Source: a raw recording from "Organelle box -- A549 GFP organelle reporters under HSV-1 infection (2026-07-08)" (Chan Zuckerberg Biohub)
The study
Live A549 human lung adenocarcinoma cells, each well carrying one GFP-tagged organelle marker, are left uninfected or infected with mCherry-tagged herpes simplex virus 1 at MOI 3 and imaged on a spinning-disk confocal every 3 h.

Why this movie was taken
It is one uninfected control field among 18 control and 32 infected fields with this marker, collected so that organelles can be compared with and without virus. Nobody chose it for what it shows. Top left: GFP-tagged TOMM70 (mitochondrial outer membrane), a maximum projection that may not span the cells' whole depth. Top right: label-free phase reconstructed from brightfield, one plane. Bottom left: the virus's mCherry channel, one plane; no virus was added here. Bottom right: Hoechst (DNA), one plane. Seven frames, at 0, 3, 6, 9, 12, 15 and 18 h after virus was added to the infected wells; 0.351 µm per pixel. Fluorescence is shown with fixed contrast and gamma 0.7, so the brightest parts can saturate. Bleaching, drift and focus are not corrected. Cells can move, divide or detach unseen between frames.

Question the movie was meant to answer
Without virus, what do the mitochondrial marker, cell shape, nuclei and cell number do over 18 h, as a baseline for the infected wells?

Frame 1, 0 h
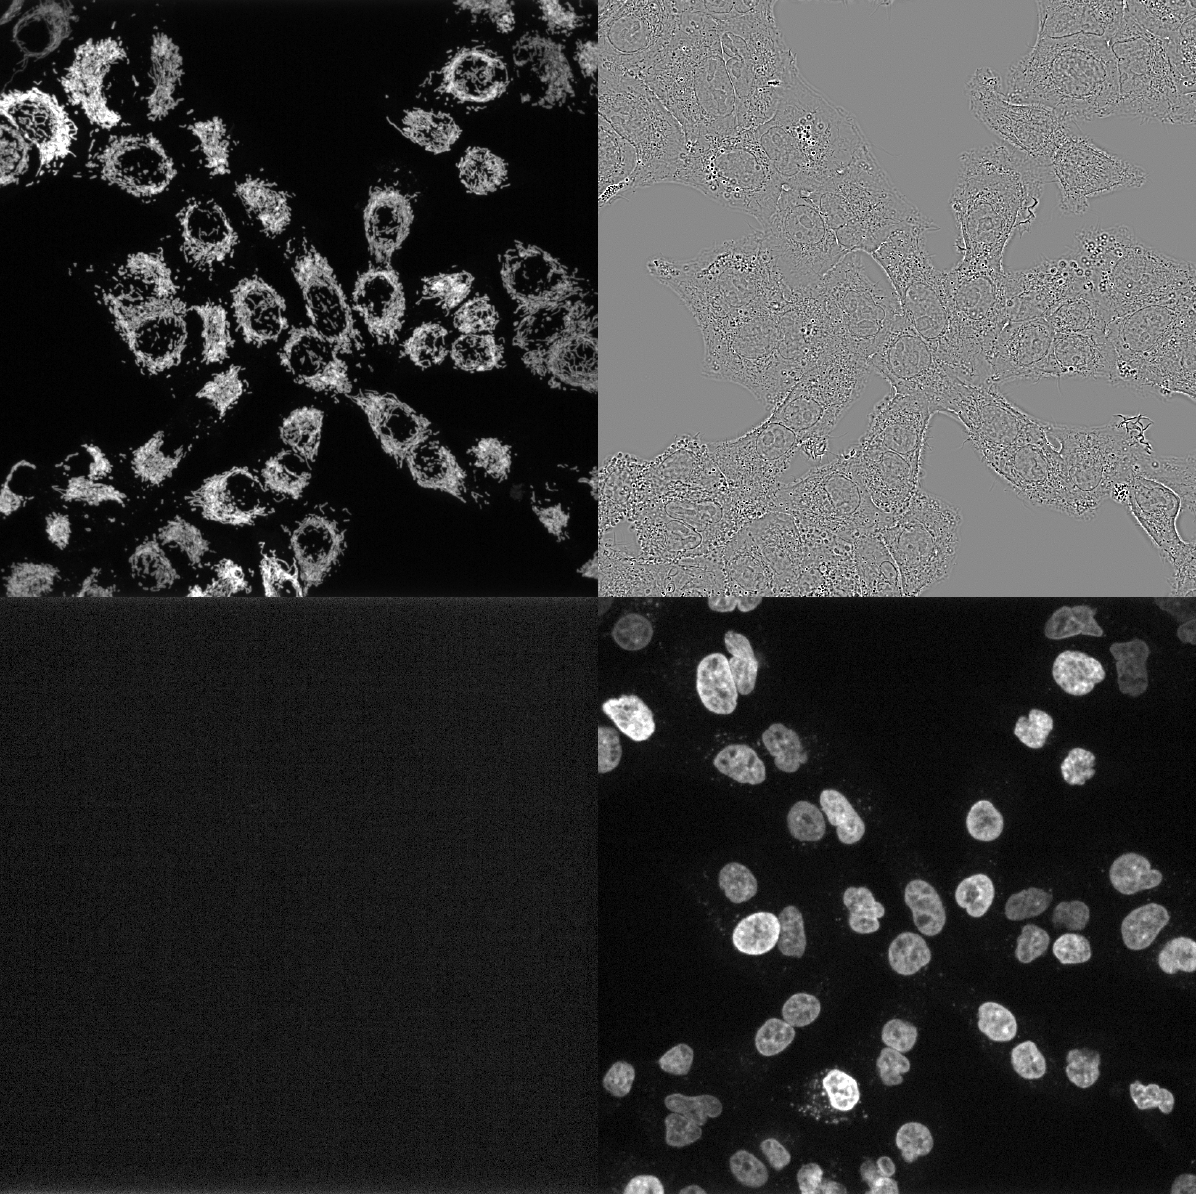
A549 cells are flat, cancer-derived lung epithelial cells that grow in adherent islands, and here they are followed without virus to show what their mitochondria, shape and number do on their own. TOMM70 is an outer-membrane receptor that passes cytosol-made precursor proteins to the import machinery, so its GFP tag outlines mitochondria but does not report membrane potential or respiration. In cells generally, fusion and fission set mitochondrial length, while microtubule motors position the organelles. In keratinocytes, HSV-1 draws mitochondria toward the nucleus and fragments them [PMC6132932], so infected wells need this baseline.

At 0 h the cells look healthy and in interphase. They are well spread, joined into islands with open ground (about 28% of the field) left to grow into, and I see no clear mitotic figures among about 55 nuclei. Their mitochondria are mostly short rods and tubules packed around the nucleus, with a few isolated rods reaching the thin periphery, so much of each cell's spread area holds few of them. Several nuclei are lobed or indented, probably ordinary variation in this aneuploid line. One nucleus stains about twice as strongly with Hoechst as the typical one and has bright puncta beside it, yet its cell keeps a tubular network; uneven dye uptake or early damage could explain this. Fainter puncta lie beside several ordinary nuclei too, so puncta alone do not mark a sick cell. The mCherry channel shows only background, as expected without virus.

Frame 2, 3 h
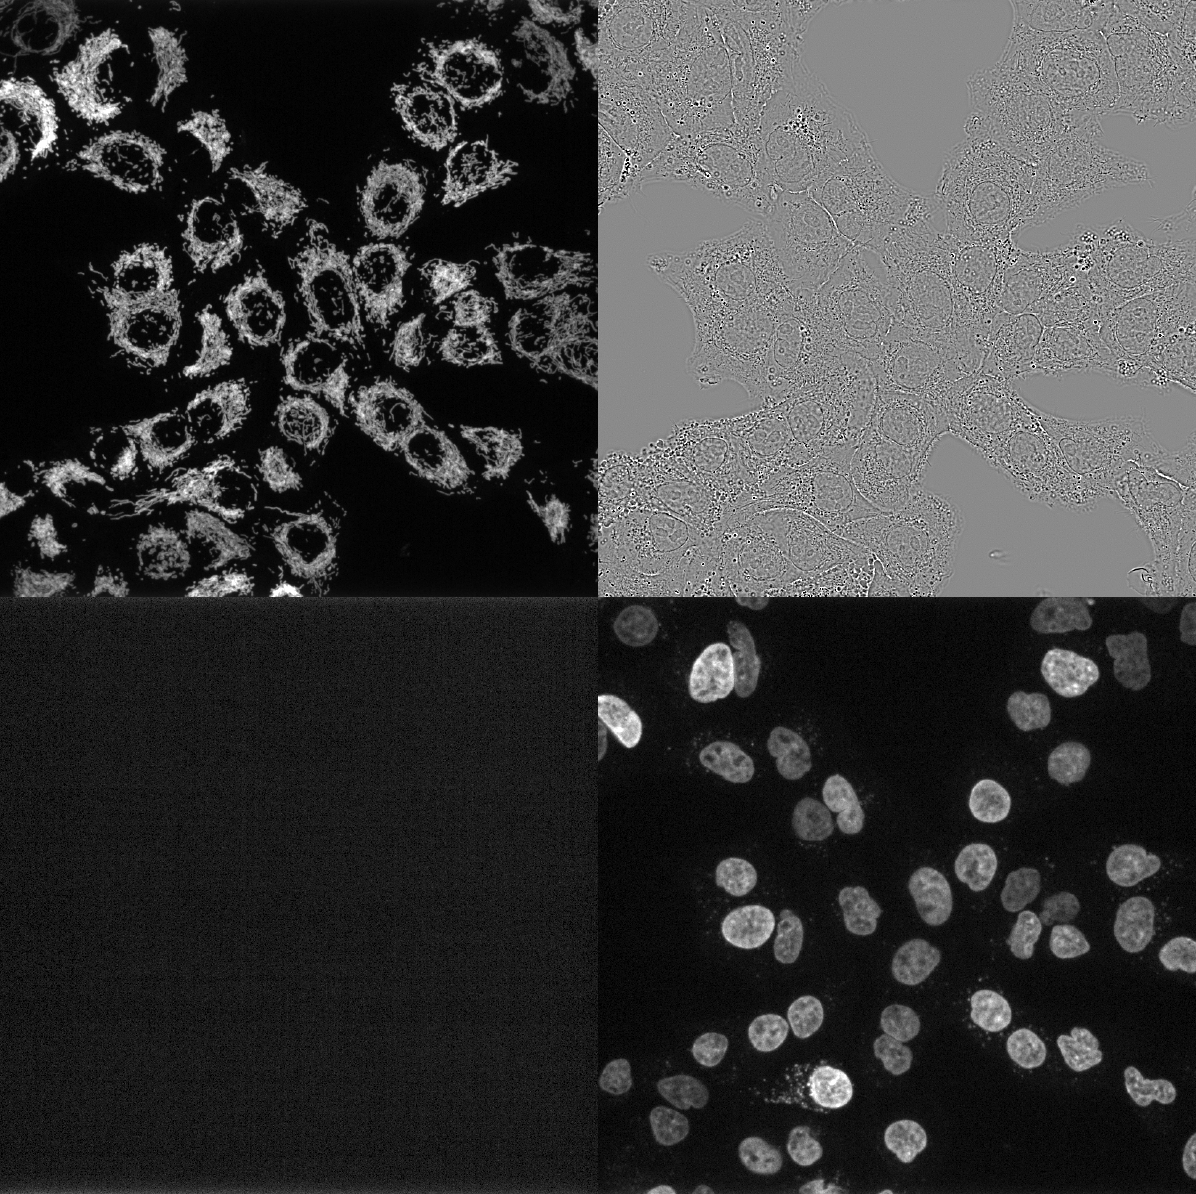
The uninfected cells are spreading and crawling without visible loss of health. The clearest case is the narrow pair at the edge of the upper-right island. Their bodies have broadened, their small lobed nuclei are larger and smoother, and their compact mitochondrial clumps have opened into looser networks around the nuclei. Adhesion and actin-driven spreading probably flatten such cells and their nuclei. The pair may be daughters re-spreading after division, but no division was seen.

TOMM70-labelled mitochondria remain short rods and tubules gathered near the nucleus. Single tubules are easier to resolve in several cells, which could reflect flattening or focus as much as any change in fusion and fission.

The cell with the brightest nucleus now sends long mitochondrial threads to one side, probably along microtubules. Its nucleus is rounder and its puncta persist, which makes early damage less likely. I see no clear mitosis or death, and cell number in the interior is roughly unchanged. The mCherry channel remains at background.

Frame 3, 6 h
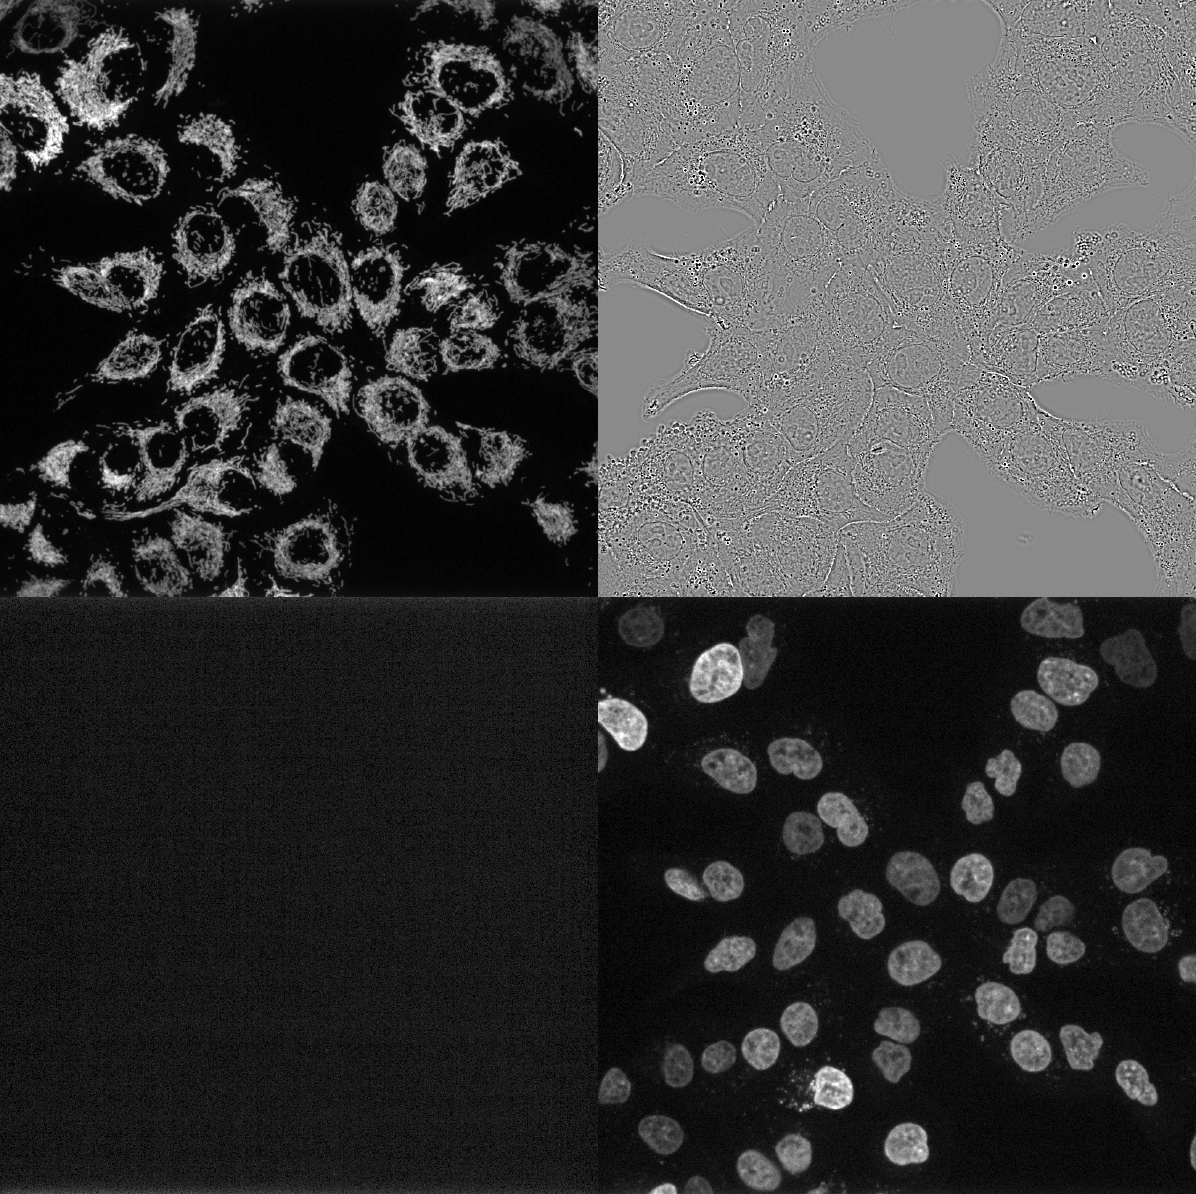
The uninfected cells are proliferating as well as crawling. In the upper-right island, one cell with a single round nucleus has been replaced by two smaller neighbours with small, lobed nuclei, so it almost certainly divided and its daughters are now in early G1. Each daughter inherited a dense tubular TOMM70 network. In other cells mitochondria fragment through Drp1 as mitosis begins and re-fuse afterwards; any such cycle here fell between frames.

A second division is likely at the left island edge, where three nuclei have become four. The large, bright nucleus is the best candidate parent, though migration blurs the lineage. That edge has lost its broad sheet, opening a bay between narrowed cells. Mitotic rounding followed by the daughters moving apart would explain this, and a few mitochondria trail in one cell's thin tail.

Elsewhere mitochondria remain perinuclear rods and tubules. The cell with puncta has drawn its threads into a tighter bundle along one process and still looks viable. I see no death, and mCherry stays at background.

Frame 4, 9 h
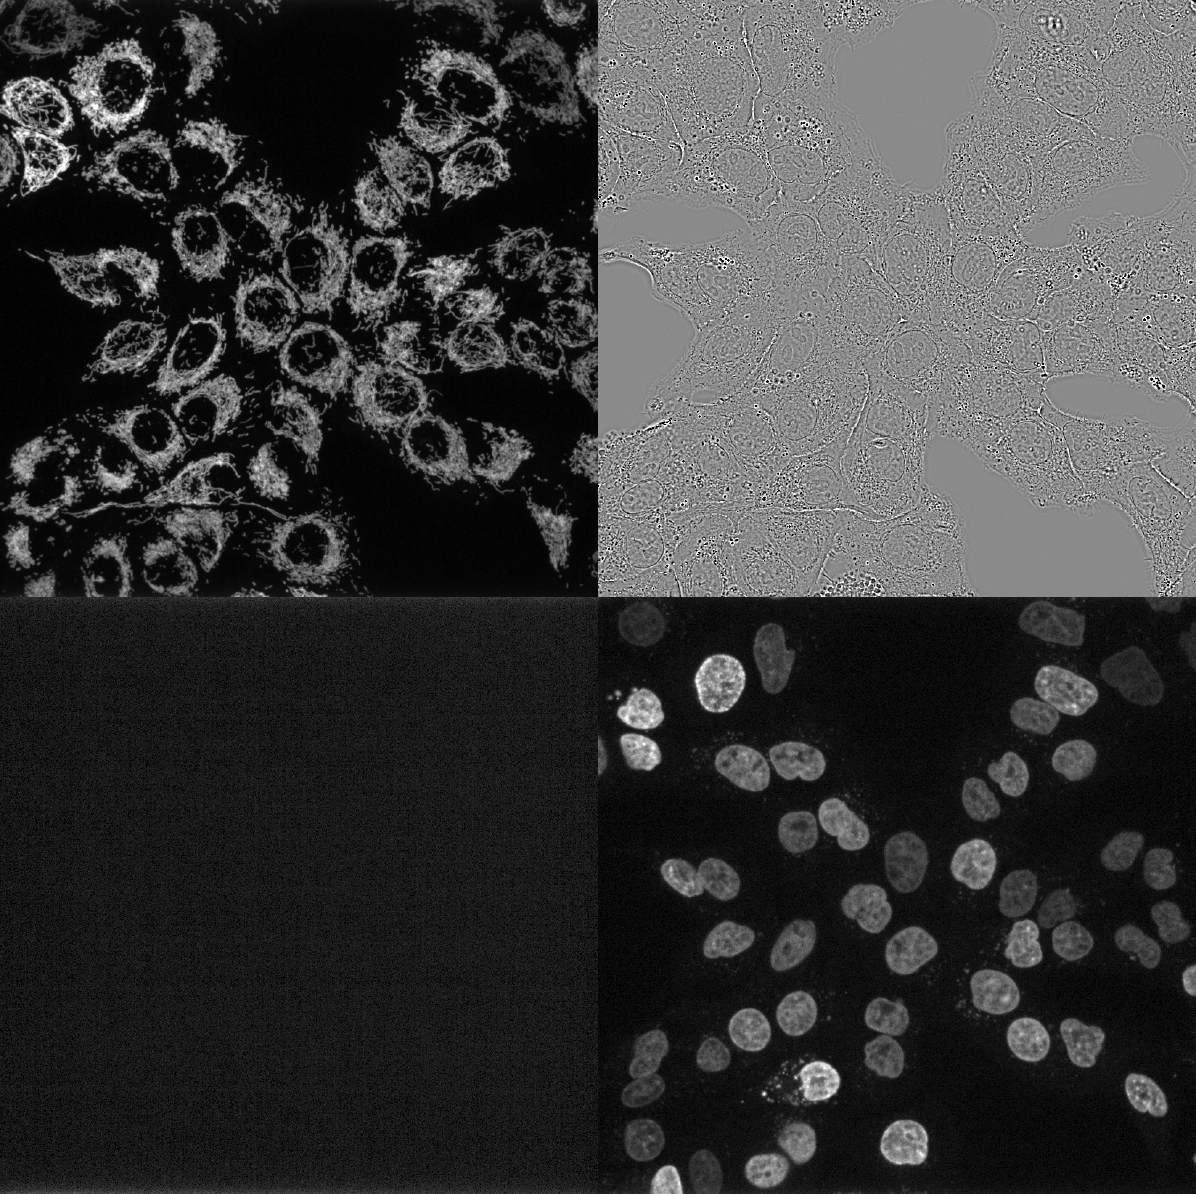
The uninfected cells keep cycling: three parents have almost certainly divided since 6 h, and a fourth cell looks ready to. At the right edge, two large nuclei have been replaced by four small ones, each within its own compact TOMM70 network. These parents may have been sister cells cycling nearly in step, though their earlier lineage is unseen. At the upper-left edge, one strongly Hoechst-stained nucleus has become two smaller ones, and its crescent of mitochondria is now shared between two tightly packed tubular networks. Those daughters are still bright, so their staining probably reflects dye uptake as well as DNA content, and it did not block division. In all the daughters, mitosis and any fission–refusion cycle fell between frames.

Beside that pair, a large bright nucleus has become rounder and its chromatin has turned coarsely speckled under a sharp rim, probably late G2 or early prophase. Its mitochondria have moved from a one-sided crescent to a full ring around the nucleus, still as rods and tubules, so they are redistributed before any breakdown into fragments.

The cell with puncta has become bipolar, drawing mitochondria into thin processes on opposite sides, probably along microtubules as it stretches between neighbours. The left-edge cells are spreading back into part of their bay. I see no clear death, and mCherry remains at background.

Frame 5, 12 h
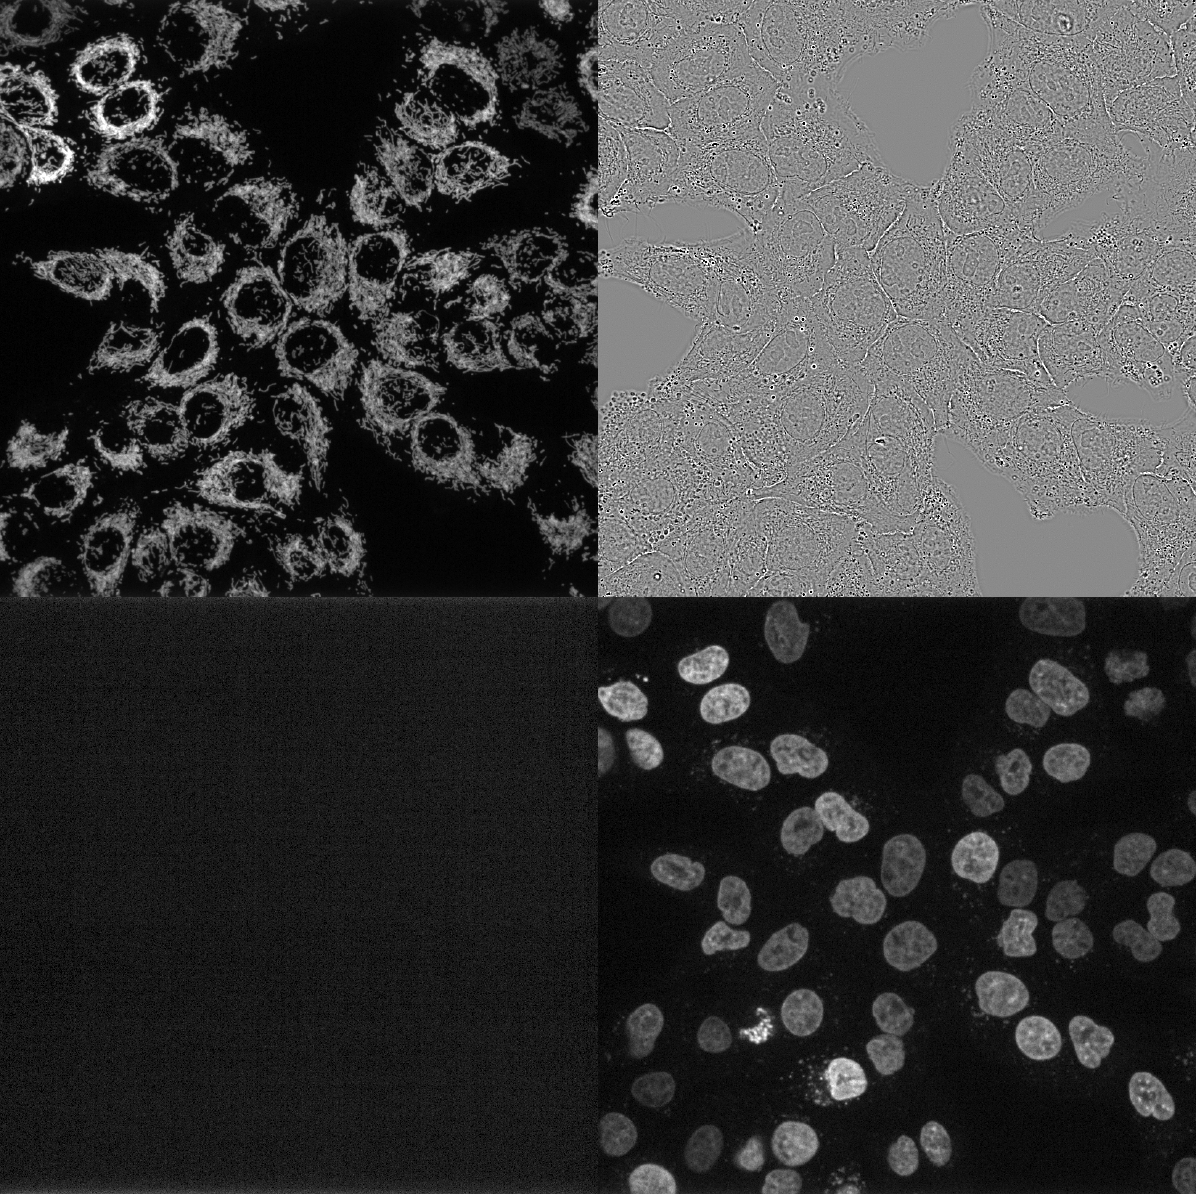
The uninfected cells keep proliferating, with three more parents almost certainly replaced by daughter pairs: one at upper left, one at upper right and one at the lower edge. The upper-left parent is the cell whose chromatin was condensing at 9 h, so that was indeed preparation for mitosis, and each daughter now holds a closed ring of mitochondria. Both daughters of the weakly Hoechst-stained, low-TOMM70 parent stay dim. This suggests that stain level and tag expression differ between cells and pass through division.

One cell in the lower-left island has exchanged its smooth round nucleus for a small, bright, irregular cluster of chromatin clumps. This is probably prometaphase, the first cell caught with individualised chromosomes. Its TOMM70 signal is about a quarter dimmer and its short tubules are spread around the chromatin without a clear nuclear hole, as expected once the envelope has broken down. Apoptotic or abnormal mitotic chromatin is possible; daughters at 15 h would favour division.

The cell with puncta has lost most of its long mitochondrial threads and regathered the network around its nucleus, so its bipolar shape was temporary. Elsewhere cells spread into the gaps, narrowing them, while mitochondria stay tubular and perinuclear. mCherry remains at background.

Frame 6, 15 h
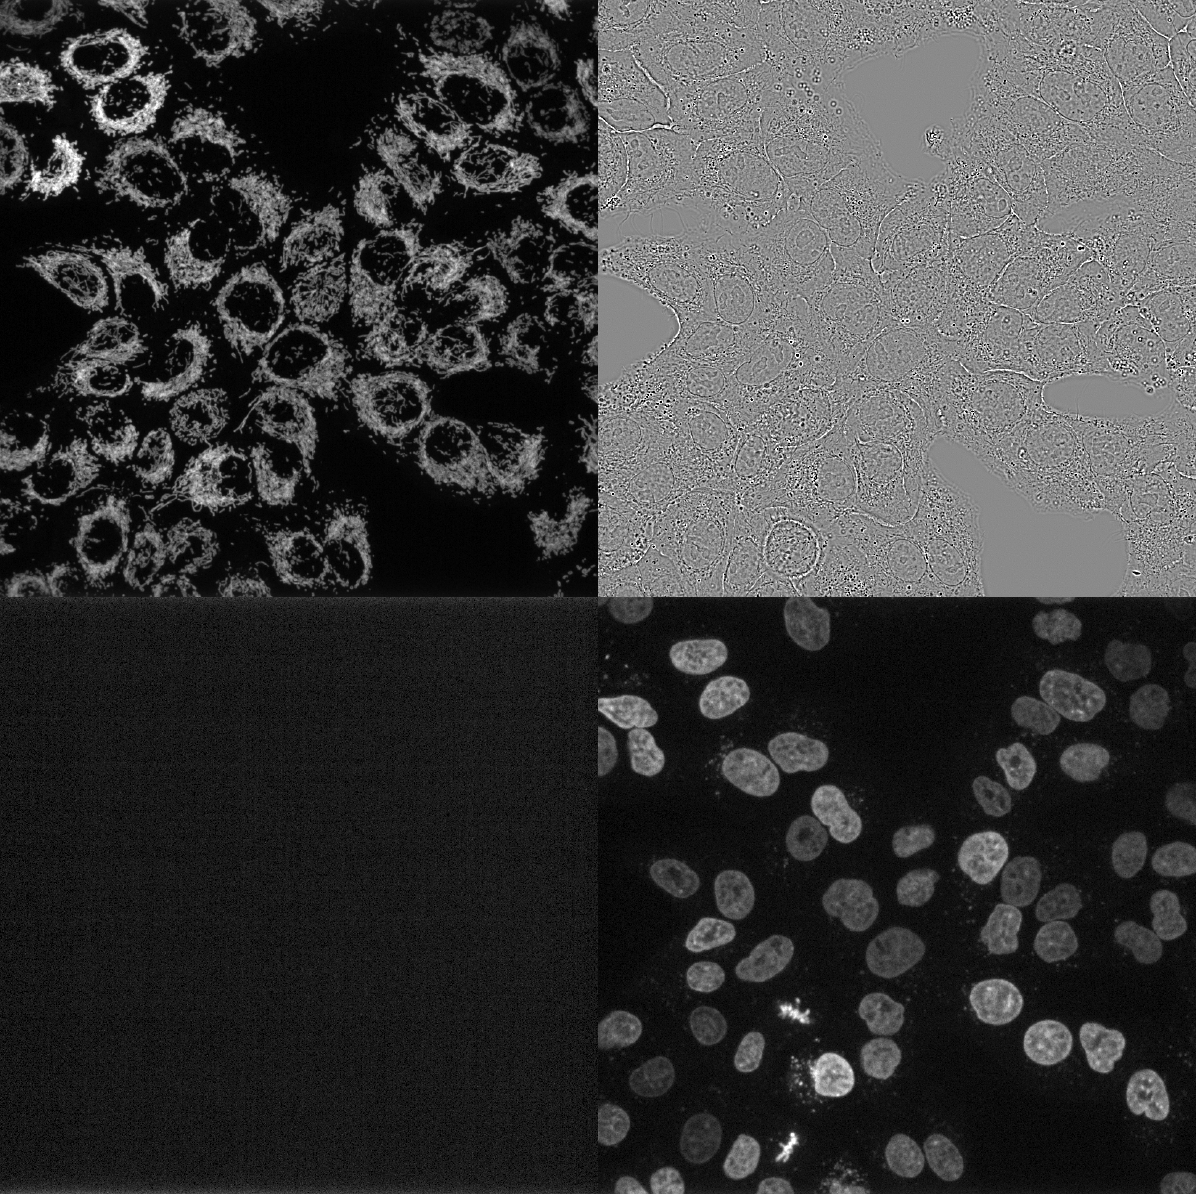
The uninfected cells are still cycling, and two mitoses are now caught directly. In the lower-left island, two round interphase nuclei have been replaced by bright, ragged chromatin bars, consistent with late prometaphase or metaphase. The lower cell has rounded up sharply in phase, as expected from cortical tension and loosened adhesion. In both, short TOMM70-labelled tubules occupy the cell interior without a clear nuclear hole; they have not broken down entirely into dots, so any mitotic fission is incomplete.

The prometaphase-like cell of 12 h probably divided: its clumps are gone and two new small interphase nuclei lie on either side of where it was, each with its own mitochondria. This favours mitosis over apoptosis, although crowding blurs the lineage. In the central island, one large oval nucleus has become two small ones, each with its own tubular network, almost certainly a completed division. At the upper-right edge, a large dim nucleus has given way to a small mottled one inside a compact network; it may be one daughter, with its sister outside the field.

The cell with puncta has extended long mitochondrial threads again, so this remodelling is reversible. Cells keep spreading into the gaps; I see no clear death, and mCherry stays at background.

